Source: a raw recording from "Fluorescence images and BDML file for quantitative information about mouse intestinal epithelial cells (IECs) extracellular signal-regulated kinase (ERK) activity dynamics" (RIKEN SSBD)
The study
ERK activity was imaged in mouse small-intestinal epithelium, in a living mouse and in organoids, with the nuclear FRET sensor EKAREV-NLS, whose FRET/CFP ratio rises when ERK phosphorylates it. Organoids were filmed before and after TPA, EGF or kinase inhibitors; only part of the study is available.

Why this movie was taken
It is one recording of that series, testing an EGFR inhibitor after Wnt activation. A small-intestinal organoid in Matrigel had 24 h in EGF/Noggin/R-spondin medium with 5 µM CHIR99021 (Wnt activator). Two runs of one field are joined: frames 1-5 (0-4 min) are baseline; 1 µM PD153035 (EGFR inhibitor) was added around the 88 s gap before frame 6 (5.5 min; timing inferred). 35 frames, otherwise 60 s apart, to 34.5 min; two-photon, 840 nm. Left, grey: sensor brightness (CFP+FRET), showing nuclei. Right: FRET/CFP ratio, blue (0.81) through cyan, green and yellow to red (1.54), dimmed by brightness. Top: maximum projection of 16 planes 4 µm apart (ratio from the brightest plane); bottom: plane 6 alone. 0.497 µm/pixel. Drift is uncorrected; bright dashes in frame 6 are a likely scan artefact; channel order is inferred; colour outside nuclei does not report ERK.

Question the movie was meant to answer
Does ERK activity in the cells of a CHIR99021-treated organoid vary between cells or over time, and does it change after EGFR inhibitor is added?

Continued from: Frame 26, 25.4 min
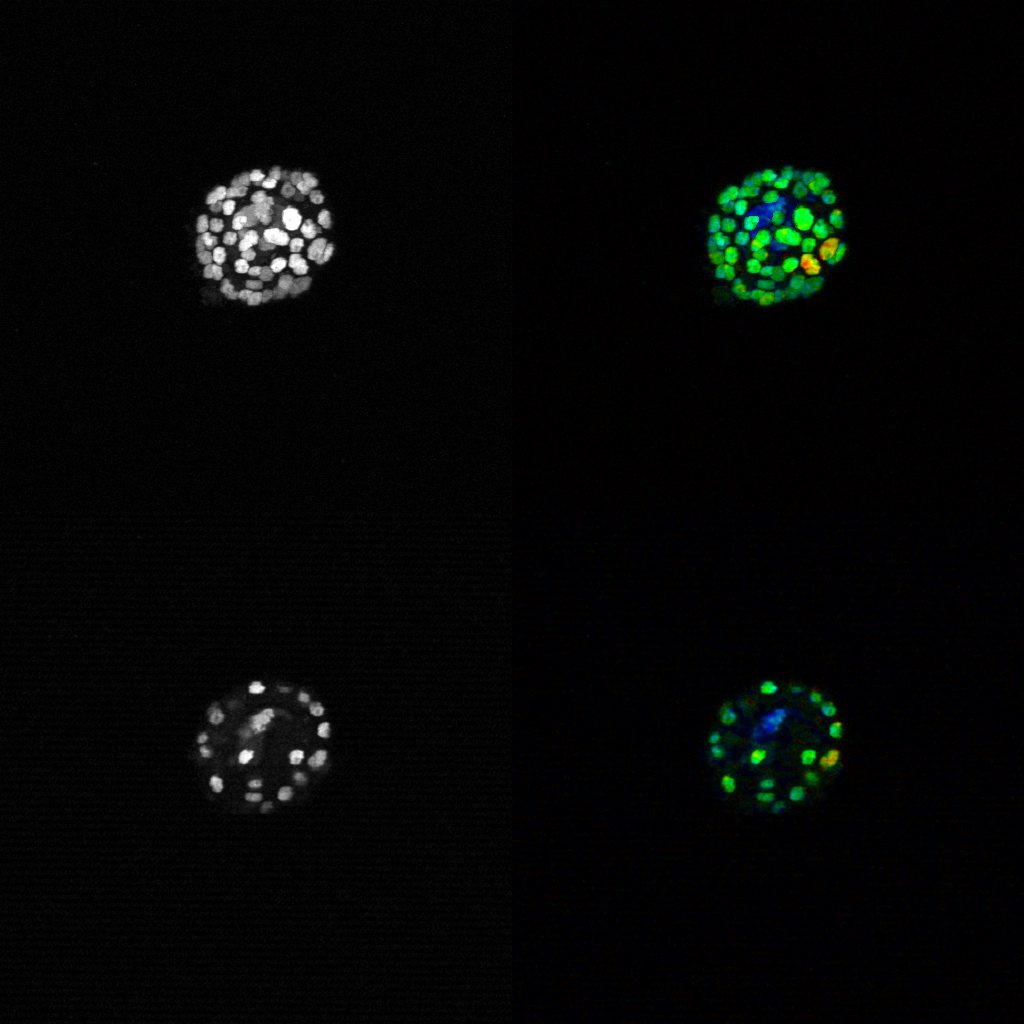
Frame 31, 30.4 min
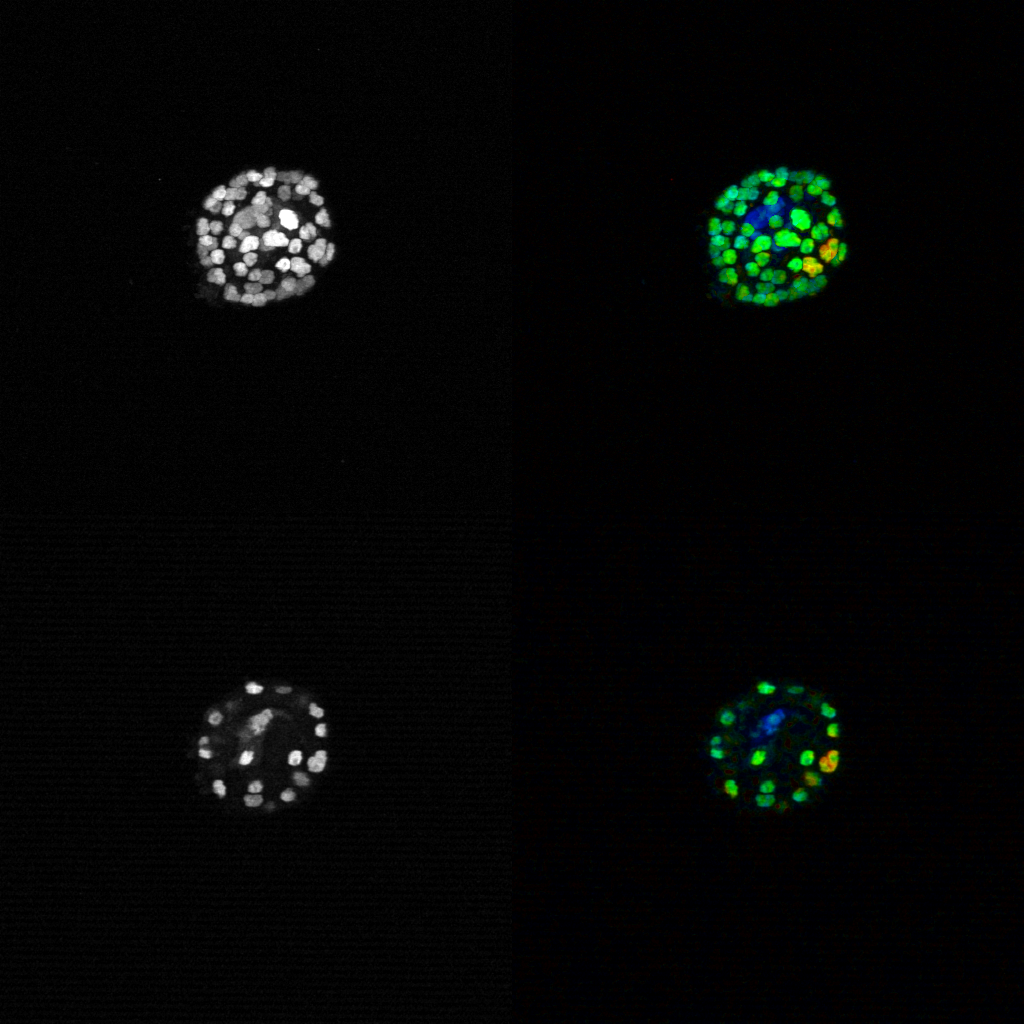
The Wnt-activated epithelium remains in its quiet state about 25 min after the presumed drug addition. Most nuclei hold their intermediate ratio, and no new high cell clearly appears outside the pair. A recovery of EGFR signalling, through drug loss or bypass, should bring scattered pulses back, and none is evident.

The pair still escapes this quiet, but its signal is not building. The inner cell drifts from about 1.37 back to 1.33 and its outer neighbour stays near 1.35, so both simply hover at a moderately high level.

Both nuclei remain intact, although both have stood above most of the epithelium since the recording began 30 min ago. So long an elevation without division weakens the CDK1 explanation, although a long late G2 could still fit. Sustained EGFR-independent ERK input is now somewhat more likely, but residual EGFR signalling is not excluded and the sensor alone cannot identify its source.

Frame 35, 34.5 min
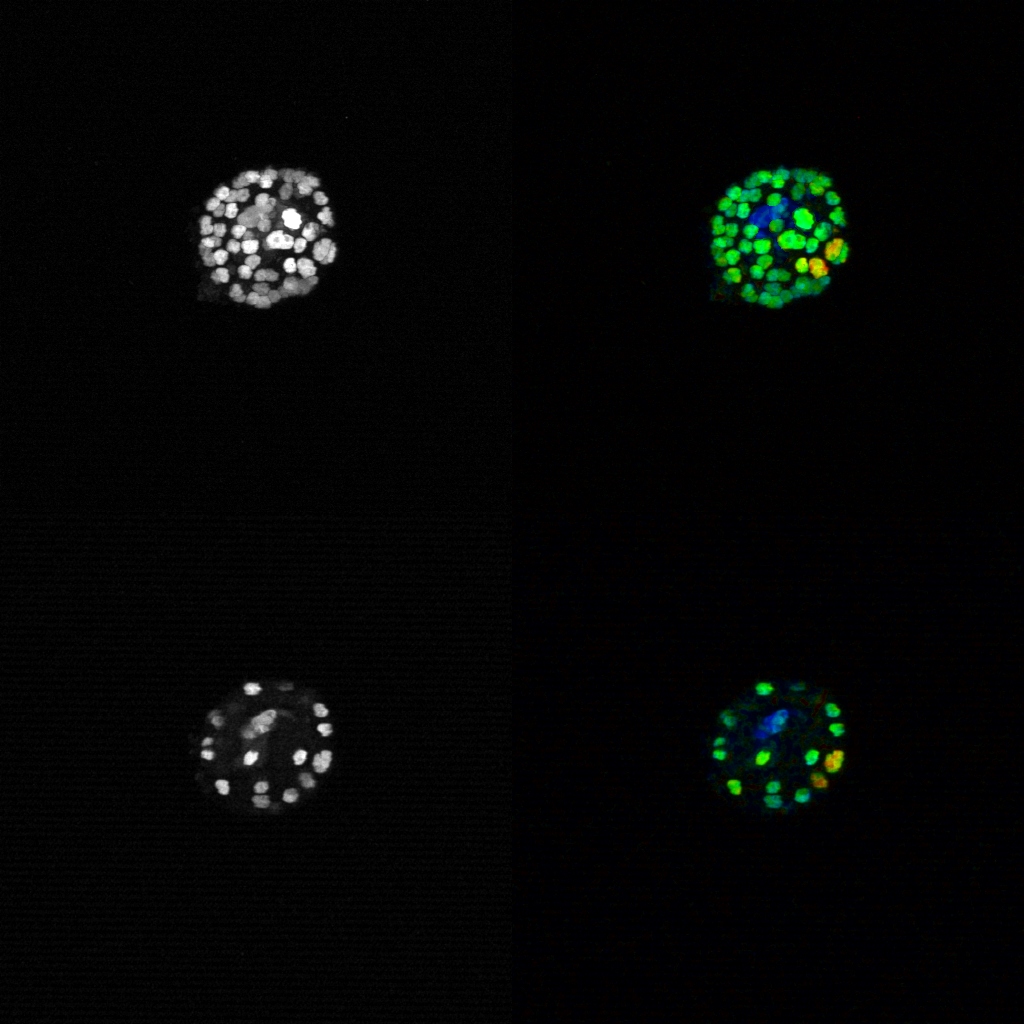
The epithelium ends the recording still in its quiet, intermediate ERK state, about 29 min after the presumed PD153035 addition, with no return of scattered high pulses. The exceptional pair stays moderately high: the inner cell fluctuates and the outer one eases slightly, and both nuclei remain intact. Elevation throughout the recording without division leaves sustained EGFR-independent ERK input somewhat favoured over CDK1, but unproven. A small nucleus touching the inner cell edges up modestly in the last two frames; it also pulsed before and just after inhibitor addition. This could be a local signal from the pair, but it is too slight and late to count as a pulse.

Overall, ERK activity in this Wnt-activated organoid varies between cells and over minutes, and most high peaks disappear within about 10 min of inhibitor. EGFR therefore probably drives most peaks and a little of the common level, which slips only slightly, while the lowest cells hardly change; the pair loses part of its signal but stays elevated. One organoid, short baseline and no vehicle control or washout limit that conclusion.

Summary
This organoid is a closed small-intestinal epithelium around a lumen. In its cells, EGFR can drive ERK through Ras, Raf and MEK, while phosphatases and feedback oppose it; CHIR99021 keeps Wnt signalling on. EKAREV-NLS reports the balance in each nucleus.

From 0 to 4 min, most cells held an intermediate ratio and a scattered minority were high. Two large central nuclei fell while other cells rose, so part of this variation was asynchronous pulsing. PD153035 was presumably added around 5 min. Pulsing continued until about 9 min, then high cells stepped down in several regions by 11 min and nearly everywhere by 16 min. The lag probably reflects drug entry, receptor block and dephosphorylation of ERK and sensor. From about 21 to 34.5 min the epithelium stayed quieter and more uniform, without clear new pulses. Most nuclei kept an intermediate ratio, slightly lower than before (median about 1.13 against 1.20), and one neighbouring pair stayed moderately high, near 1.35, with no division.

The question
The movie answers partly. Variation is clear: cells with very different ratios lie side by side at 0 min, and individual cells rise or fall between 0 and 4 min and again around 7 min. After the presumed inhibitor addition, high ERK activity declines: high cells are still common at 5.1 min, few at 11 min and nearly absent outside one pair at 16.2 min, with no clear recovery at 25.4 or 34.5 min. The projection carries this evidence, because the single plane shifts level. Prolonged imaging alone need not silence pulses: in a sibling organoid in normal medium with extra EGF, new high cells keep appearing for 29 min. EGFR therefore probably sustains most peaks, with a small share of the common level, but causation is not secured: there is one organoid, a short baseline, an inferred addition time and no matched vehicle control or washout.

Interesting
1. The pair that stays elevated after inhibitor can be followed from 0 min, when both cells were already high. The inner one fell from the top of the scale to about 1.3 by 12–14 min and then held; the outer one fell little. A part that needs EGFR may thus sit on a part that does not, through another receptor or a lesion downstream, or, less likely, CDK1 activity. Their persistence and identity are fairly certain, the cause unknown. MEK and CDK1 inhibitors, added separately, followed by cell-type and phospho-ERK staining would distinguish these.

2. The two large central nuclei fell within the same few minutes at baseline, but later rose about two minutes apart. Neighbours may share ligand pulses or a recent lineage, or this may be coincidence; confidence is low. Longer tracking with spatial correlation, plus a metalloprotease inhibitor to block ligand shedding, would test it.

3. The luminal bodies hold a very low, nearly constant ratio throughout. They are probably shed cells, in which low ATP, proteolysis or altered pH could lower FRET without reporting ERK, but their light may also be autofluorescence. I am moderately confident of shedding, not of the mechanism. A viability dye, caspase reporter, sensor-free organoids and a phosphorylation-dead sensor would help.

